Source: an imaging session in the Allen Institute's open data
# Running sharpens deep visual cortex, but the eye shifts which cells respond

When this mouse began to run, many neurons deep in its primary visual cortex seemed to change their taste in pictures. Some fell silent to a picture that had been driving them, and others came alive. It looked as though running had rewritten the cortical code.

Most of the rewriting can be traced to the eye. At the start of a run the mouse usually flicked its eye a few degrees to one side, and kept it on that side until it stopped. Each picture then fell on a slightly different part of the retina, and these cells were exacting enough for that to matter. With the eye in the same place, the resting and running cortex preferred nearly the same pictures. Running had a separate effect: it amplified the strong responses and quieted activity that the cells shared.

## The cells and what they were shown

Primary visual cortex holds a map of the retina. Each excitatory neuron responds to particular patterns of light and dark within a small region, its receptive field. The cells here lay 375 micrometres below the surface, probably in upper layer 5. That layer is known to gather input from the cortex above it and from the thalamus, and to send the result to other cortical areas and to structures that guide movement.

The 153 excitatory cells came from one 110-day-old male mouse and were imaged together for 75 minutes. They carried GCaMP6f, a protein that brightens when firing lets in calcium, so responses are given as percentage rises in fluorescence. The surrounding mesh of axons and dendrites, the neuropil, supplied a pooled measure of local activity. It began to brighten about 80 milliseconds after a picture appeared.

The mouse had been trained to lick when a repeating picture changed. On this day the spout was withdrawn and it only watched. The eight natural pictures were not its training set, but it had seen them in three earlier sessions. For an hour, a picture flashed for a quarter of a second every three quarters of a second. It changed 355 times, typically after a dozen flashes, and 183 flashes were left out. Five minutes of grey screen came before and after, and a short film ended the session.

The mouse, head-fixed on a disc, ran during 32% of the flashes, typically at 28 centimetres per second, and rested during 65%. Its pupil was about a third wider when it ran. Picture changes did not detectably set it running.

Strong responses were sparse. Of the 153 cells, 75 gave a reliable response of at least 2% to some picture, at rest or during running, and 47 of those reached that level for only one of the eight. That made 129 pairings of a cell with an effective picture. Only 27 cells exceeded 5%.

## A few degrees of eye movement change which cells respond

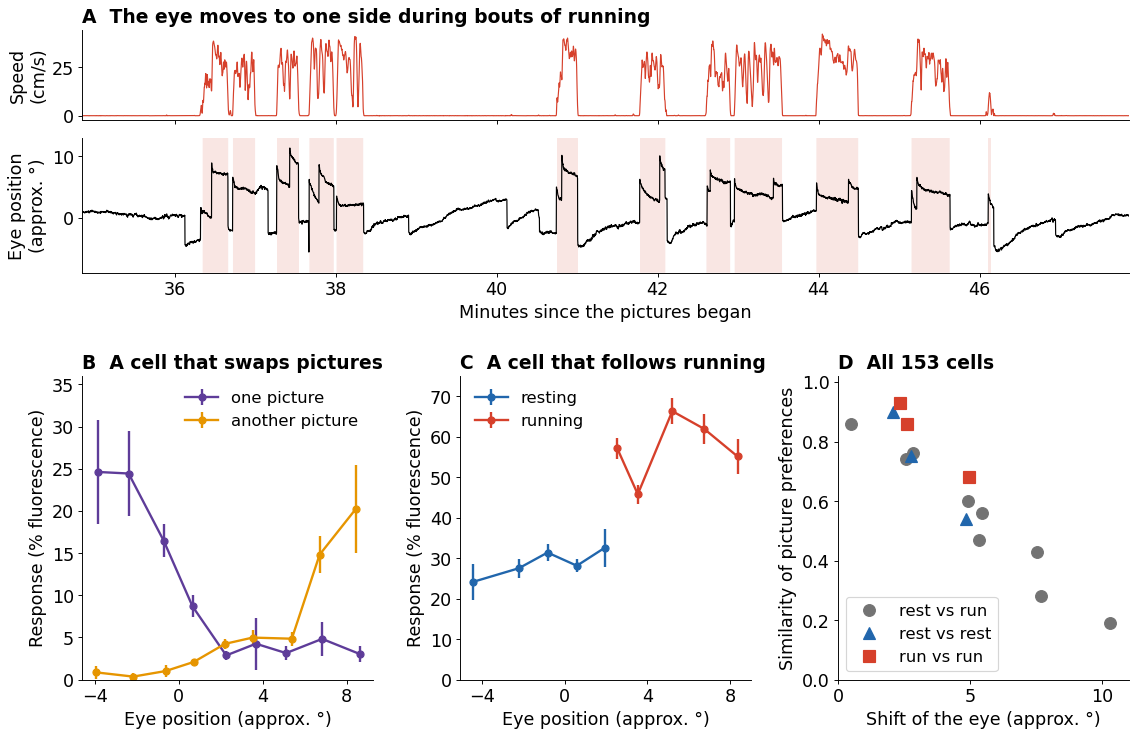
Eye and legs moved together (panel A). A saccade, a quick jump of the eye, went toward one particular side within 1.5 seconds of 33 of 40 running starts, where chance would give about three. A saccade back accompanied 29 of 37 stops. During running the eye sat about 4.5 degrees from its usual resting position, and during long rests it drifted slowly through several degrees. These angles are estimated from the size of the eye, and the true ones could be substantially larger.

Single cells were very sensitive to such shifts. The cell in panel B gave a 25% response to one picture with the eye at one end of its range, and 3% at the other end. Over the same range, its response to a second picture rose from 1% to 20%. Its favourite picture depended on where the mouse was looking. In 43 of the 75 responsive cells, eye position predicted responses beyond what running, pupil size, brain movement and elapsed time could explain.

The whole population followed a simple rule (panel D). Its pattern of picture preferences, with each cell scaled to its own variability, can be compared between two conditions on a scale where 1 means identical apart from noise and 0 means unrelated. Between rest and running the similarity was 0.64. With the eye in nearly the same place it was 0.86, close to the 0.89 between early and late parts of the session. With the eye 10 degrees apart it was only 0.19. Running was not needed for the loss: two sets of resting flashes, with the eye 5 degrees apart, had a similarity of 0.54.

The change was immediate. On 124 occasions a saccade interrupted a series of flashes of one picture. In 117 of them, the population's response moved in the direction expected from how those cells treated that picture and those eye positions at other times. The average correlation with that expectation was 0.34, against zero for the wrong picture. The new pattern was there on the very next flash. It also appeared after the 57 saccades in which the mouse simply kept running or kept resting.

The likely mechanism is plain. Receptive fields move with the eye, so an edge that fitted a cell's field slides out of it and into another's. A general signal about eye position fits poorly, because it should raise or lower a cell's responses to all pictures together. A slip in focus could not easily produce opposite changes for two pictures in one cell either. Receptive fields were not mapped, however, so the mechanism is inferred.

Eye position does not explain everything. Which picture was shown, and whether it had just changed, accounted on average for 8% of the flash-to-flash variation in a responsive cell. Eye position added 4%, and running and pupil size together added 3% that mostly overlapped with it. Most of the variation stayed unexplained. During the film, the mouse ran with its eye shifted by less than a degree on average, and the similarity between running and resting showings was still only 0.73. The running showings all came first, which muddies that comparison, but running may reshape responses to moving scenes more than responses to still ones.

## Running amplifies the strong responses

Some cells cared about running itself. The cell in panel C above responded at about 30% wherever the resting eye pointed, and at about 55% during running. Across the population, the strongest tenth of responses, judged over both states, grew 1.8-fold with running, and 1.7-fold at matched eye positions. Those strongest at rest grew only 1.1-fold, or 1.5-fold with the eye matched. The weak remainder changed little, so the average over all cells and pictures rose by only about a fifth. Running concentrated activity in the cells that a picture suited best.

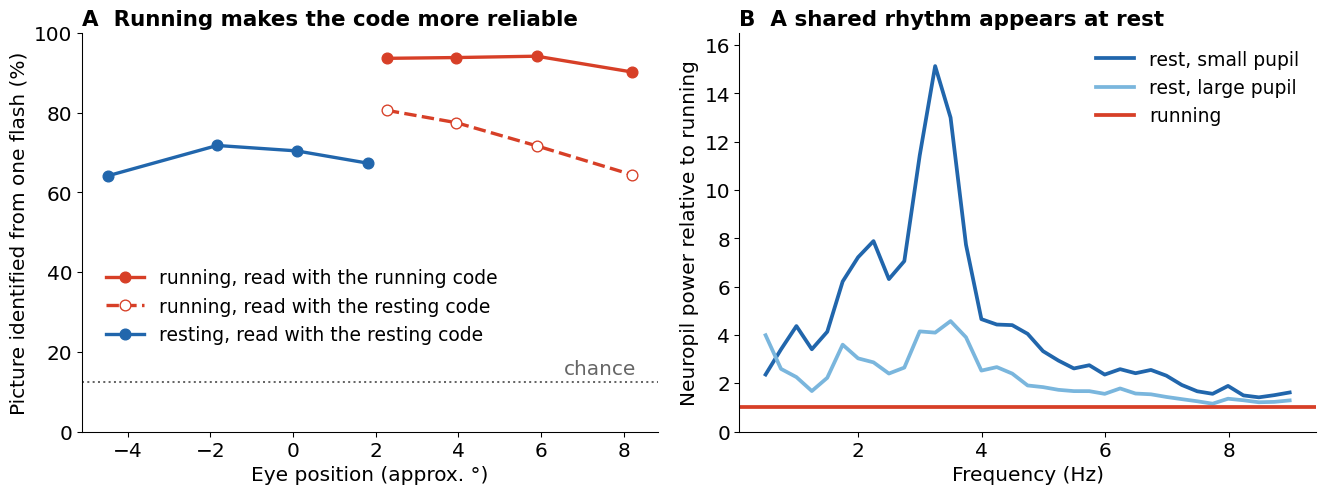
The pictures became much easier to tell apart (panel A). A simple weighted readout of the cells identified the picture from a single new flash 93% of the time during running and 68% at rest, where guessing gives 12.5%. The gap remained at matched eye positions, 93% against 67%. A wide pupil without running brought no benefit: resting accuracy was 68% with either a small or a large pupil.

The two effects of running work against each other for any circuit that listens to these cells. A readout fitted to the resting cortex scored 81% during running when the eye stayed near its resting range, better than it did at rest. It fell to 64% when the eye was about 8 degrees away. A readout that had met the running eye positions coped well across them, so the information was still present, carried by different cells.

Better coding during running is well established. Christensen and Pillow (2022) found it throughout mouse visual cortex and attributed it to more reliable single cells. Changes in local inhibition and in thalamic input are the usual candidate mechanisms, and this session cannot separate them. It does show that a cell apparently suppressed by running may only have lost sight of its preferred feature.

## At rest the circuit pulses about three and a half times a second

During rest the neuropil fluctuated more at all slow frequencies, and most of all in a rhythm near 3.4 cycles per second (panel B above). With a small pupil, power around that frequency was 12 times its running level. With a large pupil it was four times. The cell bodies showed a weaker version, with a twofold difference. Movement of the brain is an unlikely source, since it was greatest during running, when the rhythm was weakest. Visual input seemed to feed the rhythm. At similar pupil sizes it had 2.4 times more power during the flashes than on the grey screen afterwards. It was at least as strong during the film, so it did not depend on regular flashing.

Cells also fluctuated together more at rest. The flash-to-flash correlation between well-separated cells averaged 0.013 at rest and 0.005 during running. Both values nearly vanish if the neuropil signal is subtracted in full, so they may reflect the same widespread fluctuation.

Some apparent teamwork came from the eye. Among 1,035 pairs of cells responding to the same picture, 120 had a correlation above 0.2, and 63 were opposed, with a correlation below −0.1. With eye position accounted for, those counts fell to 70 and 12. Running and pupil size could explain the partners about equally well, but fewer of the rivals. Two cells can look like rivals merely because they favour different directions of gaze.

Rhythms near 5 cycles per second are known to follow familiar stimuli in mouse visual cortex (Gao, Lim and Chubykin, 2021). This one may be a slower relative. A loop between thalamus and cortex that rings under visual drive when arousal is low would produce it, though that is a guess. The rhythm is unlikely to be the main reason that resting responses were less informative, because it varied nearly threefold with pupil size while accuracy stayed the same.

## The cells respond to saccades and stir before a run

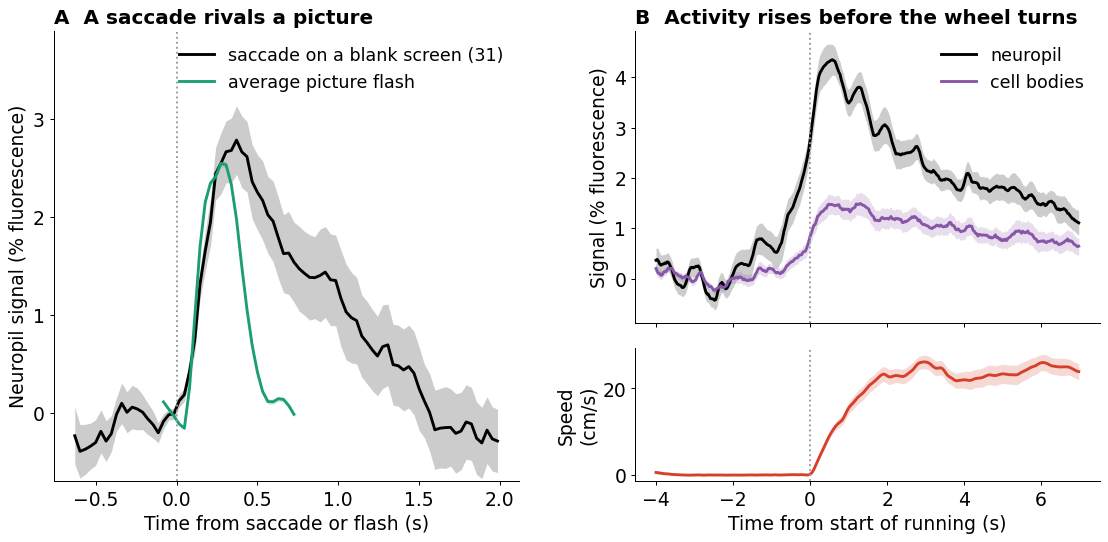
Even on a blank screen, a saccade was followed by about as much activity as a repeated picture (panel A). Across 31 blank-screen saccades, the neuropil brightened by an average of 2.1% and the cell bodies by 0.6%. For the average picture flash the figures were 2.1% and 0.5%. Cell-body averages this small may include much stray neuropil light. The 13 saccades made without any running gave responses just as large, although the pupil widened after every one, so arousal may contribute.

Across blank-screen and picture periods, roughly 25 to 65 cells responded reliably to saccades, depending on how much neuropil signal is removed. Most did so weakly, and about ten distinguished the two directions. A cell's saccade response was unrelated to the size of its picture response. The pattern of cells that marked saccade direction during the pictures also marked it on the blank screen, correctly ordering 90% of pairs of opposite saccades. It therefore did not depend on a picture sweeping across the retina.

Miura and Scanziani (2022) showed that mouse visual cortex receives a direction-specific saccade signal from the pulvinar, a higher-order part of the thalamus. It survives silencing of the retina and has more influence in deeper layers. The responses here fit that pathway. They do not prove it, because the screen's edges still moved across the retina, and saccade direction was tied to starting and stopping.

Activity also rose about half a second before the disc turned (panel B). In that interval the neuropil was already up by 1.8%, rising in 34 of 40 starts, and the cell bodies were up by 0.4%. The pupil was just beginning to widen, and the brain had barely shifted. Most of the rise remained in the 25 starts with no saccade just beforehand. It could be an early arousal or motor signal, or a response to postural movements that the disc did not register.

## Most adaptation happens after one flash

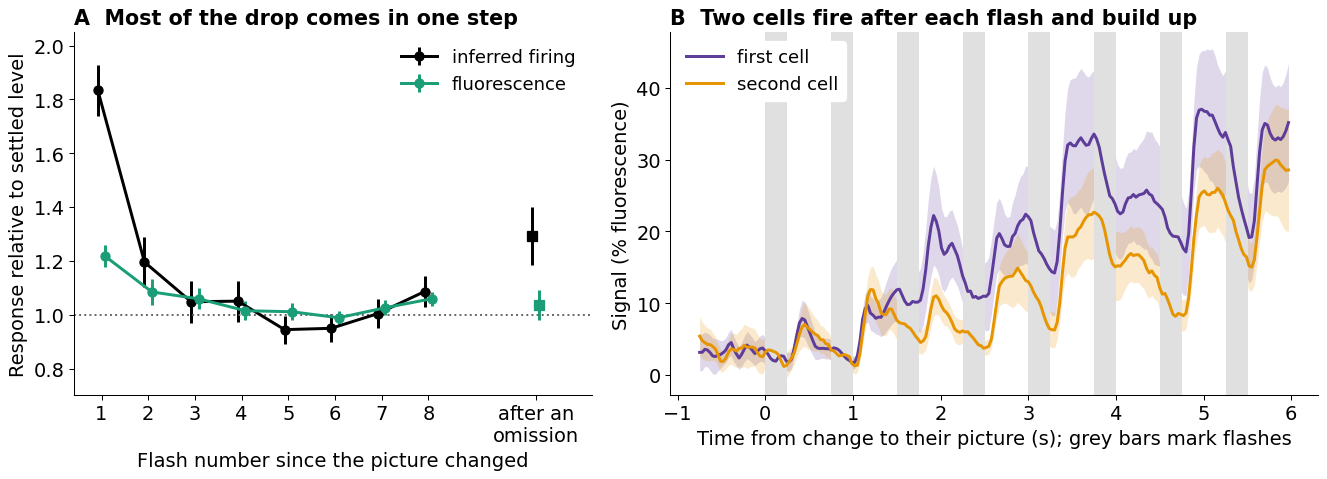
When the picture changed, the cells that it suited responded more strongly than they did to later repeats (panel A). The ratio was 1.2 in fluorescence, allowing for the fading glow of the previous response, and 1.8 for firing inferred from the calcium signal. About two thirds of that excess was gone by the second flash. At rest the drop was complete in one step, while during running it was more gradual. Its proportional size in fluorescence was the same in both states, and the emphasis on change needed neither a task nor a reward.

Recovery was slower. One missing flash lengthened the grey gap from 0.5 to 1.25 seconds. The next response was 1.3 times the settled level in inferred firing, and not detectably raised in fluorescence. Overall the pause restored roughly a sixth to a third of what repetition had removed, though more at rest than during running. No cell responded reliably to the missing flash itself. In this task, omission activity is known to be prominent in a class of inhibitory cells, the VIP cells (Garrett and colleagues, 2020), which were not labelled here.

A process that sets in with one flash and partly outlasts a second of grey could be short-term depression of the active synapses, or fatigue in the cells that feed them. Either would make a new picture stand out without the circuit having to predict anything.

## Two distant cells build up together

A few cells broke this pattern. Four responded reliably when a picture disappeared. The two strongest preferred the same picture and fired most about 120 to 150 milliseconds after it went off (panel B above). Their responses grew with repetition. By the sixth to tenth flash, their inferred firing in the gap was 3.5 and 4.6 times that after the first flash, or two to three times in fluorescence, and it also grew when the mouse stayed at rest. When a flash was omitted, their firing ran on until about 0.8 seconds after the last picture and then faded. No fresh burst followed, so the burst needed a picture's end.

The two lay more than a third of the imaged field apart, too far to be one cell counted twice, yet they tended to fire on the same occasions. In 297 resting gaps after their picture, both fired in 87, where independent cells would have coincided in about 42. Their correlation remained near 0.5 after allowing for eye position, pupil size, repetition and the neuropil. It was 0.16 during other pictures.

One guess is that they see an afterimage. Repeated exposure could leave a growing negative imprint of the picture in earlier visual stages, which the grey screen then reveals. Shared input or a connection between the cells could explain their joint firing. They were singled out from many cells, so they show that such pairs exist and say little about how common they are.

## An hour changes little, but a film recruits other cells

With running and eye position allowed for, the typical response fell by about a fifth over the hour. About a fifth of the 129 cell and picture pairings declined reliably, and roughly half as many grew. Cells whose resting brightness dimmed most tended to lose most, so part of the decline may be bleaching or drifting focus and not habituation. An hour of repetition altered picture preferences less than a five-degree movement of the eye did.

Many cells that ignored the pictures were perfectly capable of responding. Of the 78 without a clear picture response, about 24 gave repeatable responses above 10% at particular moments of the film. Motion and a greater variety of features probably supplied what eight still pictures lacked. The population's inferred firing during the film was 1.6 times that during the picture hour at rest, and twice as high during running, but largely because the film had no grey gaps. Against the flashes alone, the ratios were 0.9 and 1.3.

## What this suggests about the circuit

In this one mouse, deep visual cortex appeared to report the picture as it fell on the retina, with little tolerance for displacement. Eye position helped select the responding cells, running set how clearly they stood out, and the preceding flashes adjusted their strength. Some cells in the same population were also active around eye movements.

The habit of looking to one side while running may belong to this animal alone. Saccades in head-fixed mice are known to accompany attempted head turns (Zahler and colleagues, 2021), so it could reflect the posture this mouse adopted on the disc. The cells' sensitivity to small displacements is more likely to be general.

